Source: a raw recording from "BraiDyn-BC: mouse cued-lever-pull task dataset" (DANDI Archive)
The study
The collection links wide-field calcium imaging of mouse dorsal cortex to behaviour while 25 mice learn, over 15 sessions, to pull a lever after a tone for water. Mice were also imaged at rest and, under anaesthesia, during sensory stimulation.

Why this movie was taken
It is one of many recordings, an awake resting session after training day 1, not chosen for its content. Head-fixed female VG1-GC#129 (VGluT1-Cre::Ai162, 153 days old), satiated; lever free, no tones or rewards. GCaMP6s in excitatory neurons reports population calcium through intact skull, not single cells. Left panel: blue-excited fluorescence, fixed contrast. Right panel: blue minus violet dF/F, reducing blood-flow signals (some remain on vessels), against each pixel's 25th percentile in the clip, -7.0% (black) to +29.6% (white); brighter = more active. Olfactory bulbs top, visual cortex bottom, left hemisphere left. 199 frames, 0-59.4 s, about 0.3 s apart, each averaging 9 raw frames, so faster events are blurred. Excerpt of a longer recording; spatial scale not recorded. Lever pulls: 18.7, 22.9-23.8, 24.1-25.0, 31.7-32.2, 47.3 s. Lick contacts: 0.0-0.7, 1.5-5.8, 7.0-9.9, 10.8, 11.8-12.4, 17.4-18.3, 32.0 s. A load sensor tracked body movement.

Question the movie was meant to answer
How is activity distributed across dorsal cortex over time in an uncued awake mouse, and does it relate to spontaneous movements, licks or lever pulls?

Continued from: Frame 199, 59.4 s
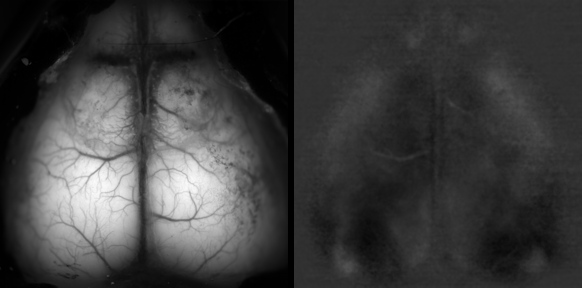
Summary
Excitatory neurons of the dorsal cortex form linked regional maps, coupled across hemispheres and tuned by thalamic input and arousal; GCaMP6s reports their summed calcium, outlasting the spikes. Until about 10 s, while the mouse moved and licked, activity alternated between a frontal-to-lateral network, presumably orofacial and somatosensory, and visual cortex; broad peaks followed at 10.2 and 12.3 s. A quieter state with brief retrosplenial activity (15.6, 17.1 s) gave way to cortex-wide engagement from 17.4 s, before the 18.7 s pull. Bilateral somatosensory activity accompanied the 22.9-25.0 s pulls, and broad activation the 31.7 s pull.

As the body fell still, the dynamics changed. From 35.1 s the cortex fired one-frame bursts separated by troughs (35.1, 36.9, 37.8, 39.0, 42.3, 49.8, 52.5, 54.9 s), steeper than any rise before 34 s and without recorded licks or pulls. They resemble up-state-like cycling, though drowsiness was not measured. The 47.3 s pull brought only a modest response. Visual cortex often differed between hemispheres. By 59.4 s weak frontal-lateral strips and small visual foci remained beside suppressed V1 cores.

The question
Partly. Activity moved among frontal-lateral, retrosplenial and visual territories, mostly in both hemispheres, with cortex-wide episodes between. Some of it tracked body movement: averaged over 2 s, the load sensor ranked closely with the bulbs (correlation 0.82) and presumed mouth-whisker cortex (0.72), but not with anterolateral frontal or retrosplenial cortex (about 0.2). Licks and pulls explained less. The frontal-lateral strip was strong in a lick gap (6.0-6.6 s), weak during licking (7.5 s) and active in a still mouse (42.0 s); cortex rose before one pull, yet was nearly quiet at 47.1 s before another. The eight bursts fell where movement averaged only 0.2-0.6 of the session mean, so gross movement is an unlikely cause. Five pull episodes, slow calcium, vessel residue, 2 s movement averages and no face or pupil record prevent a causal answer.

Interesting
1. Bursts replaced movement-linked activity when the mouse was still. Two other resting mice in the collection show similar one-frame rises, while this mouse during its later task shows none as large. Brief bilateral events in some GCaMP6 lines are epileptiform, but those are usually largest in anterolateral cortex and rare in visual cortex (PMC5604087); these peak mostly in visual cortex with changing maps. I am confident in the pattern, not the cause; field potentials, pupil and face video would test it.

2. Presumed limb-trunk cortex was relatively spared in several bursts, and V1 emptied before flanking visual strips (38.1-38.4, 39.6, 53.1 s), with the deeper trough on the left at 50.4 s and on the right at 53.1 s. Local inhibition, thalamic input or unequal eye input may differ. Confidence is moderate, since blood flow may deepen troughs and area borders are presumed; retinotopic mapping and single-eye stimulation could test it.

3. The bulbs followed body movement over seconds, probably through sniffing, but stayed low in most bursts, sometimes brightening as cortex fell (37.5, 39.6, 50.1 s) and sometimes not (38.4, 53.1 s). Confidence in a link to bursts is low. Record breathing and align many bursts to sniffs.

